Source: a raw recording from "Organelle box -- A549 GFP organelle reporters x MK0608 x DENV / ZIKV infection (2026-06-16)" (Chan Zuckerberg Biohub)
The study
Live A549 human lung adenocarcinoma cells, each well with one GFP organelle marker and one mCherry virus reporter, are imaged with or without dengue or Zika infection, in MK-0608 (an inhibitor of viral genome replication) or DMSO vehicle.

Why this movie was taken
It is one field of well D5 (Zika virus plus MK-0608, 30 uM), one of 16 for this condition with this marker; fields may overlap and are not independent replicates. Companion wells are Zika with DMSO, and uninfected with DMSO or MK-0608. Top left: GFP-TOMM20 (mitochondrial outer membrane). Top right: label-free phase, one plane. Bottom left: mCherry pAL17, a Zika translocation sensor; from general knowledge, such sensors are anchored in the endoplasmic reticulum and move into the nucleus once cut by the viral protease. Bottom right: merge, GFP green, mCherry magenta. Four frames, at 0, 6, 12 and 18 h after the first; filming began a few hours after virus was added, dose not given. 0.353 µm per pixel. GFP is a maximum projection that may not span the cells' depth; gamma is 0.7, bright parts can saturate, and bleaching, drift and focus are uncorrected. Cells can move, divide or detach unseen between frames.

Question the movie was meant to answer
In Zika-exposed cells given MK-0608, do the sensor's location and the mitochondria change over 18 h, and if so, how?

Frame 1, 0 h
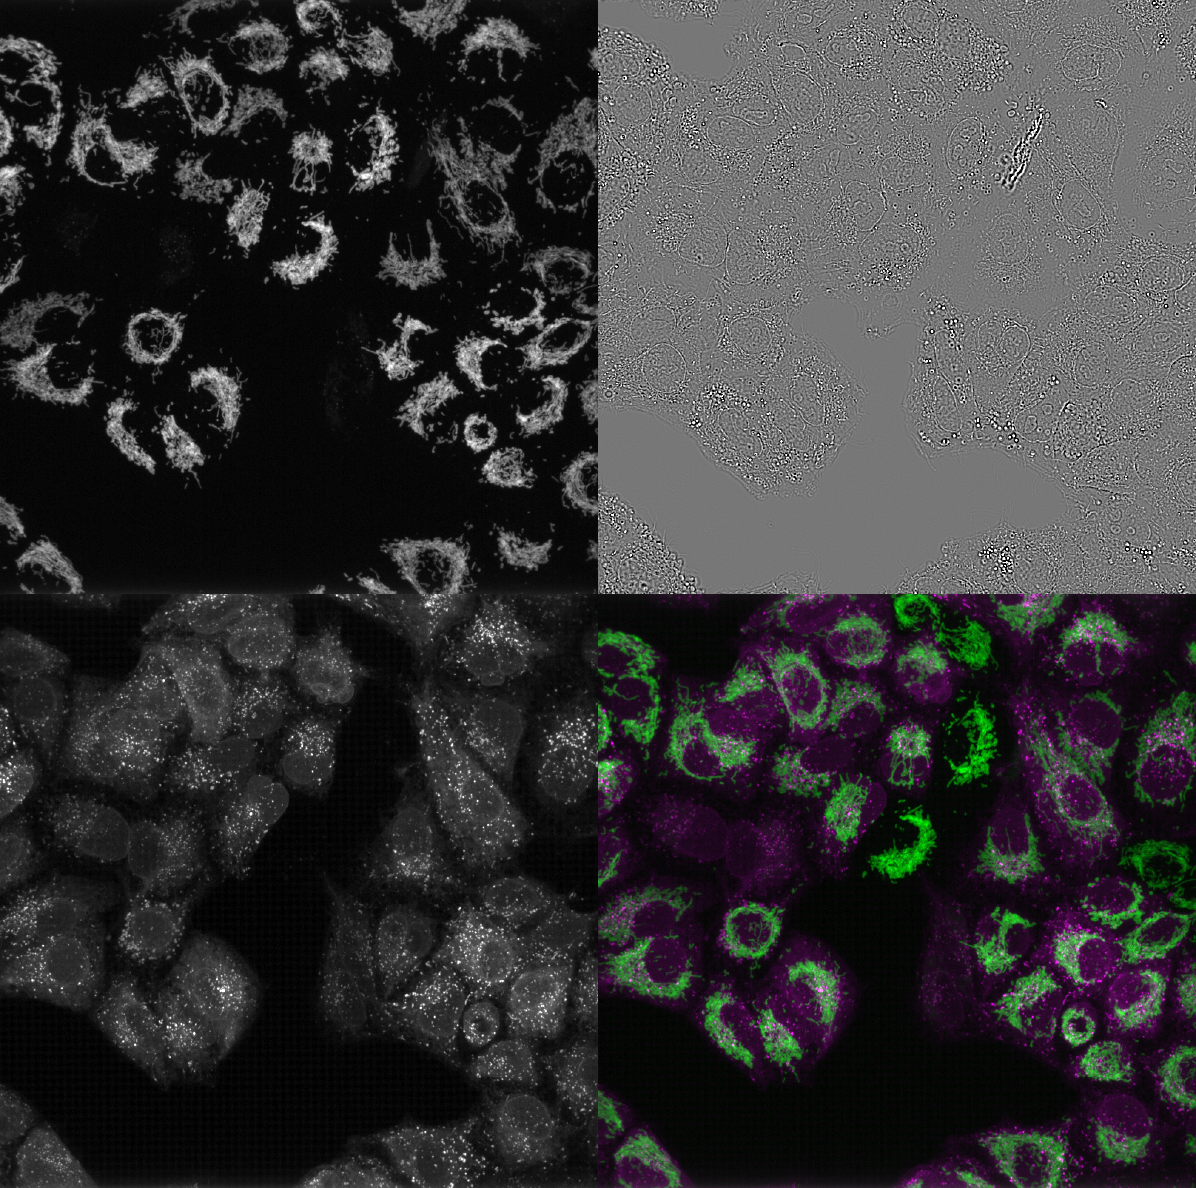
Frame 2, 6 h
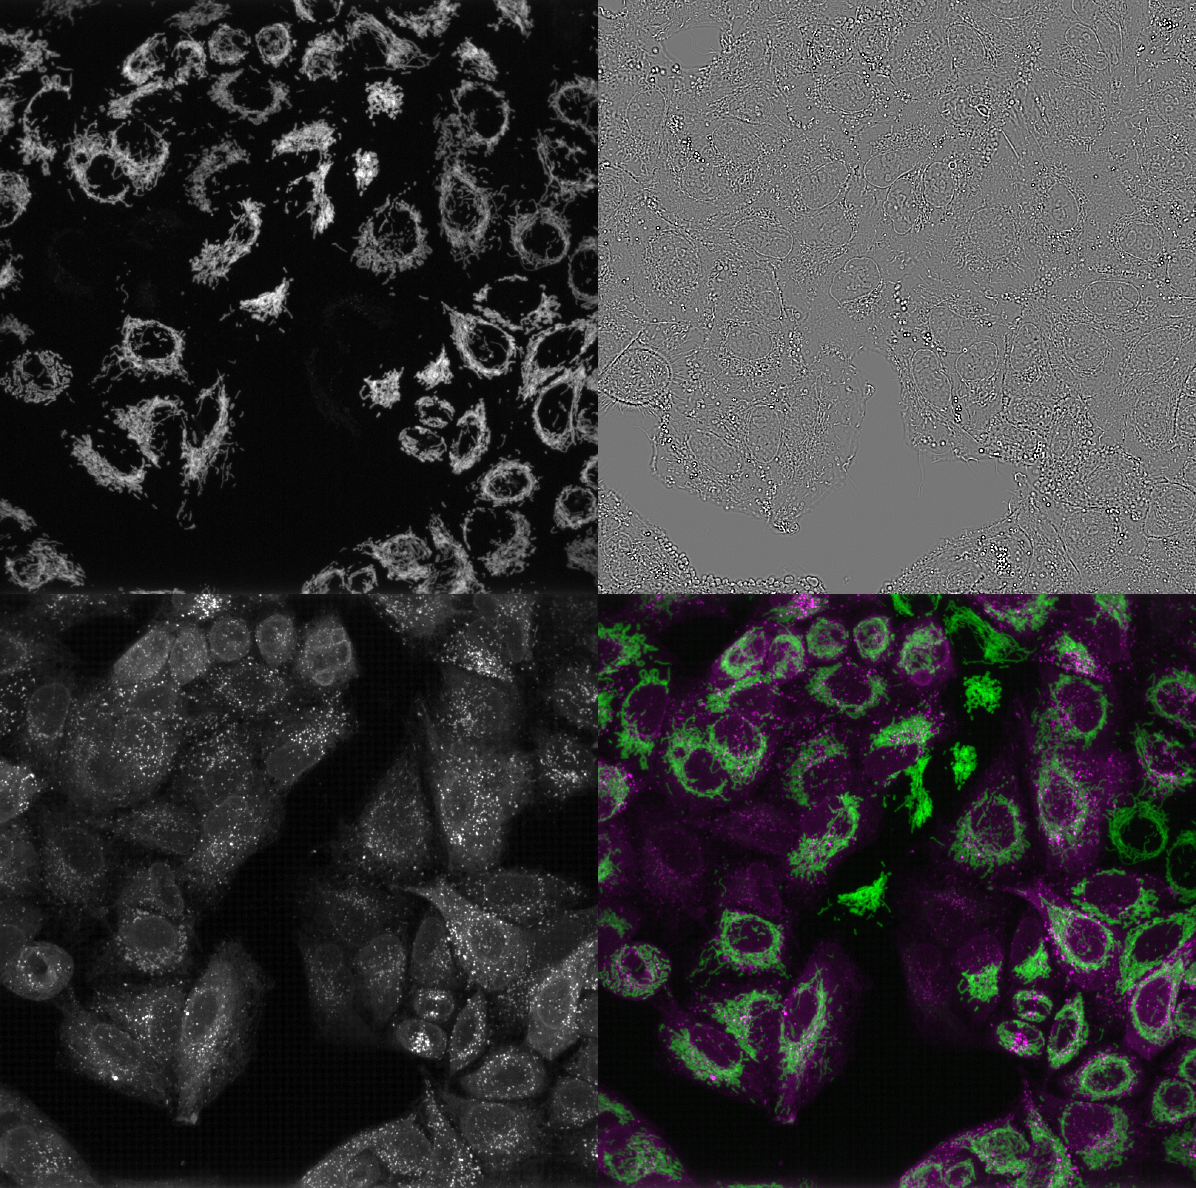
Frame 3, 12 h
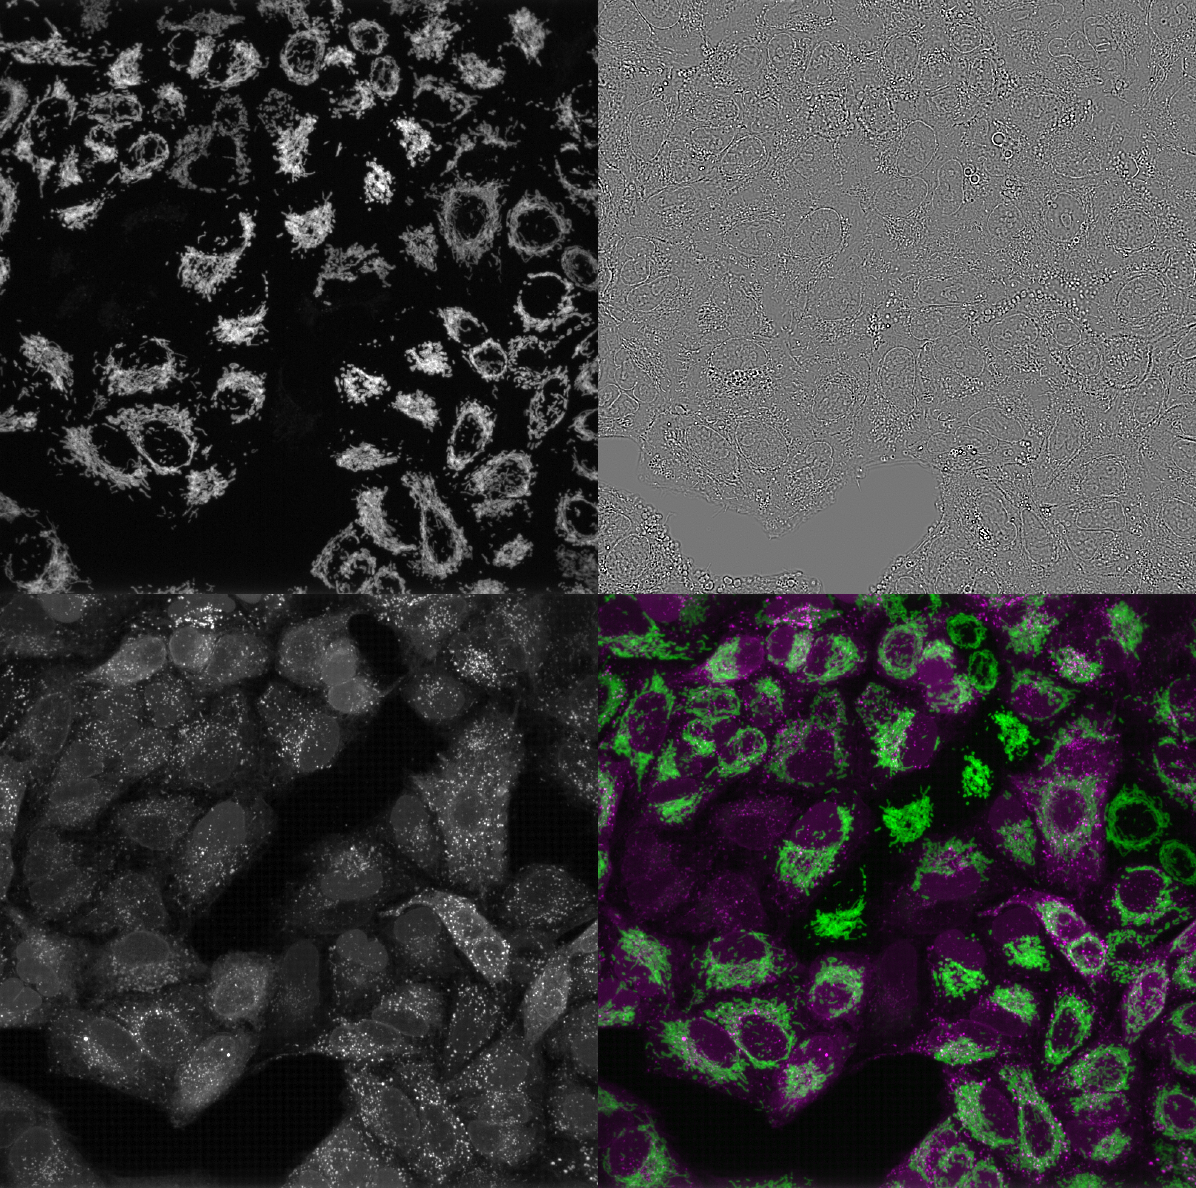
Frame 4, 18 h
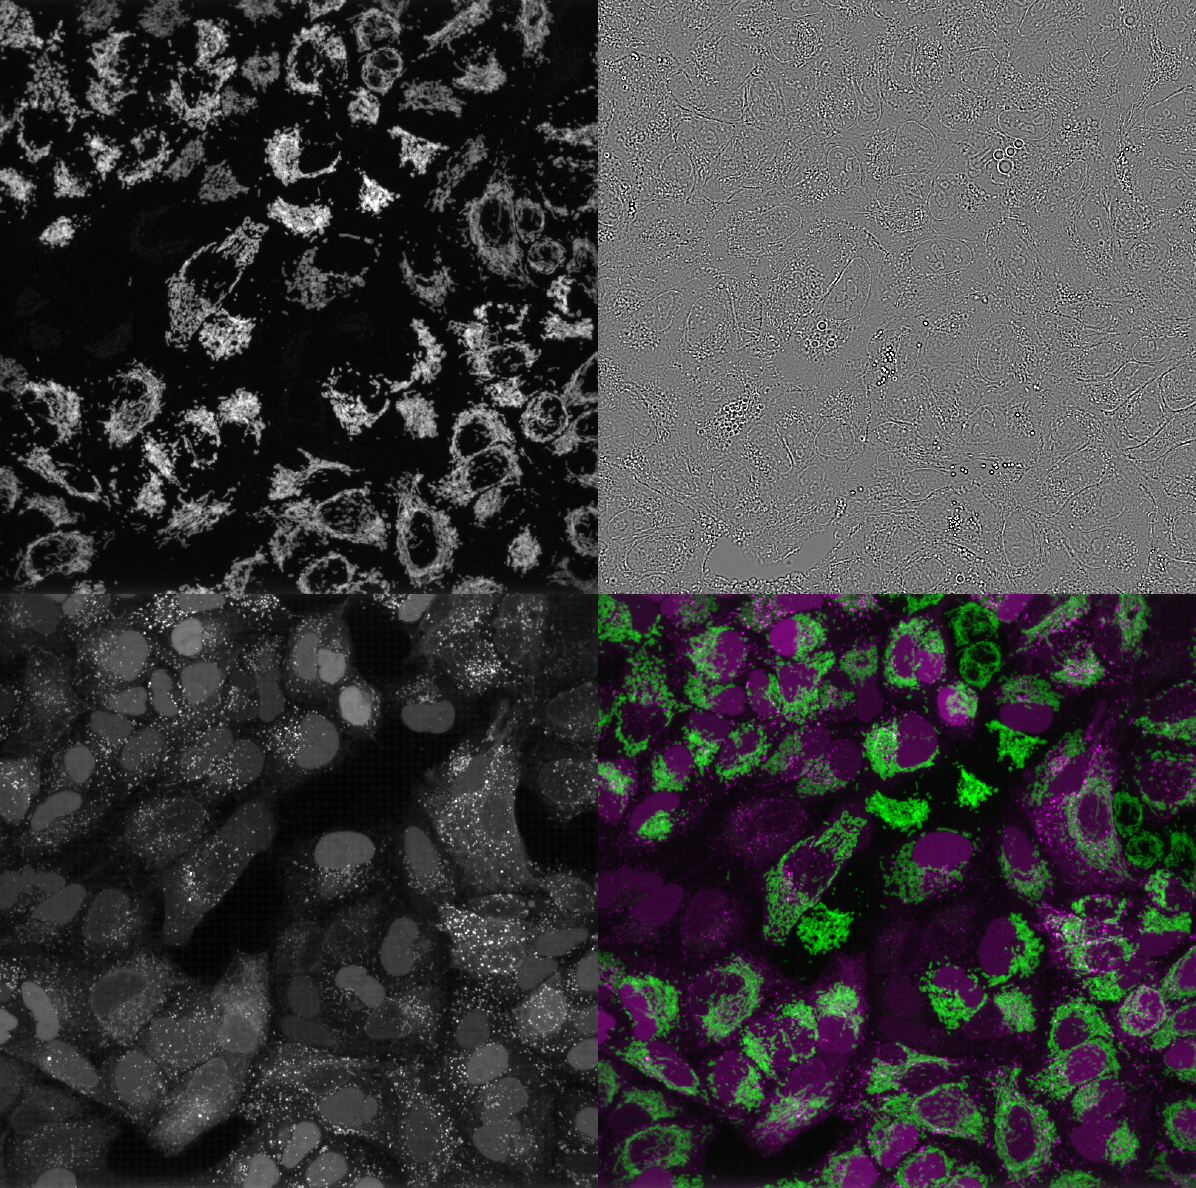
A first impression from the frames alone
Broad, late sensor relocation despite MK-0608, appearing within one 6 h interval. Frames show mostly cytoplasmic, punctate sensor through 12 h, with only doubtful nuclei, then smooth lit nuclei in many separate cells by 18 h. The lit cells do not form a focus around the few doubtful 12 h cells. From established knowledge, cleaved sensor accumulates and a polymerase inhibitor should limit protease. Inference: many cells entered together and crossed a threshold late, either because replication partly escapes the drug (for example, slow activation of the nucleoside to its triphosphate in A549 or drug depletion) or because protease from incoming genomes slowly accumulates cut sensor. These make different predictions and the movie cannot separate them.

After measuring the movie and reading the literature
Zika sensor still reaches nuclei despite MK-0608
In three overlapping-or-neighbouring fields of one Zika-exposed well given the replication blocker MK-0608, a sensor of the viral protease still filled many cell nuclei by 18 hours, with less filling at 12 hours than in the one untreated infected field examined; whether the drug caused that lag is untested.

What could not be tested comes first. There is one well per condition, one infected vehicle field was opened, and there is no viral RNA or protease measurement. The drug's effect and the mechanism are therefore inferences.

What is seen is clear. The sensor is mostly in cytoplasmic puncta at 0 and 6 h in the main field, and at 18 h many nuclei are smoothly filled. Counting smooth bright patches, with no hand placement, gives 0, 0, 16 and 45 at 0, 6, 12 and 18 h. Two other fields of the same well reach 48 and 16. Two uninfected fields, one with the drug, never exceed 3. Filling thus follows virus exposure in the fields examined. Projection could lay cytoplasm over nuclei, and the sensor's projection is not stated, but uninfected fields prepared the same way show no such filling. Reduced size and gamma cannot create smooth nuclei in infected fields alone. The four-frame excerpt can, however, make a gradual rise look sudden.

The first reader's timing is too sharp. Filling has begun by 12 h in the main field and is plain in D5_9. Six matched cells brighten from 12 to 18 h, and another early faint cell does not. Lit cells do not surround the early ones, yet they are mildly clustered.

Compared with the one vehicle field, filled area at 12 h is lower in 3 of 3 drug fields. By 18 h it is higher in 2 of 3 and lower in 1. I favour incomplete inhibition that slows the signal, at about 65%. In Vero cells the drug's EC50 values against Zika run from 1.3 to 20 uM depending on the assay, and 22 uM lowers viral RNA by 1.7 log, so some escape at 30 uM is ordinary. Against this, 11 uM nearly abolished antigen there, and two fields have no deficit at 18 h. A difference between wells (20%) or protease from incoming genomes (10%) could also produce what is seen.

Evidence went against one of my own measures. Hand-placed nuclear ratios gave 11 of 31 'lit' nuclei in an uninfected field at 12 h, because points read from a small sheet missed the nuclei. I no longer rely on those values, and I withdraw the claim that the signal is dimmer with drug.

No paper comes with the record. The nearest opened papers give the drug's inhibition of Zika in bulk Vero cultures (PMC4862633) and nuclear filling of a similar reporter in dengue infection (PMC9640912). Only their combination is new. The practical point is that 30 uM MK-0608 should not be assumed to be a full block in this dataset.

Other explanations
1. Less effective drug or virus in well D5, or well position, so that the 12 h difference is not a drug effect or the drug barely acted: about 20%. For: one well per arm, one DMSO field; field spread inside D5 at 18 h (0.020-0.069) is larger than its difference from DMSO. Against: all 3 D5 fields are lower at 12 h, but they are not independent.
2. Protease made from incoming genomes accumulates cut sensor while replication is fully blocked: about 10%. For: the drug does not stop primary translation; the signal is late. Against: no filling at 6 h, then a large rise in the main field and D5_9. Weak, since few time points cannot tell amplification from slow accumulation, and D5_8 median hand ratio hardly rose (1.49 to 1.55, unreliable placement). Not excluded.
3. Spread from early cells: about 4%. For: mild clustering (p=0.006). Against: no focus around 12 h cells (p=0.37); clustering also in DMSO.
4. Projection, drug, crowding, focus or display artefact: about 1%. Uninfected fields treated the same way do not fill.
A shared threshold crossed in one interval is not supported.

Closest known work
Nearest opened: PMC4862633, 7DMA (MK-0608) against Zika in Vero. Same: drug, virus, dose-dependent inhibition around this dose; viral RNA onset at 10-12 h. Differs: Vero, bulk or fixed readouts, no per-cell protease sensor.
PMC9640912 opened: FlavER, ER-anchored protease-cut NLS reporter; nuclear signal from about 8 h, half-maximal about 14 h in dengue-infected U2OS, mock negative. Same: principle and time scale. Differs: dengue, no antiviral tested in the passages read; antiviral screening proposed.
PMC7851548 (Pahmeier 2021 reporter): could not be opened, so prior drug tests with such reporters are not excluded. PMC5697845 and PMC6300258: abstracts only.
What is left as new: only the combination, Zika sensor filling in A549 under MK-0608.

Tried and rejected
First automatic detector: misses lobed nuclei and draws false outlines; up to 14 objects in an uninfected field. Hand ratios from sheet-read coordinates: failed their own control, 11/31 above 2 in uninfected B5_7 at 12 h, through misplaced points; replaced by smooth-patch area, chosen after seeing that failure but run unchanged on all movies. Pooled Fisher tests in a check (12 h 32/122 vs 28/52, 18 h 95/163 vs 39/60) use partly unreliable placements and treat cells as independent; not relied on. Focus around early cells: not found. Dimmer signal with drug: withdrawn. One D5_9 matched cell had a wrong coordinate and was dropped. Display, saturation, drift and repeated frames: rejected. Sensor-panel sharpness falls with time in the infected and uninfected fields measured, so it does not explain infection-specific filling.

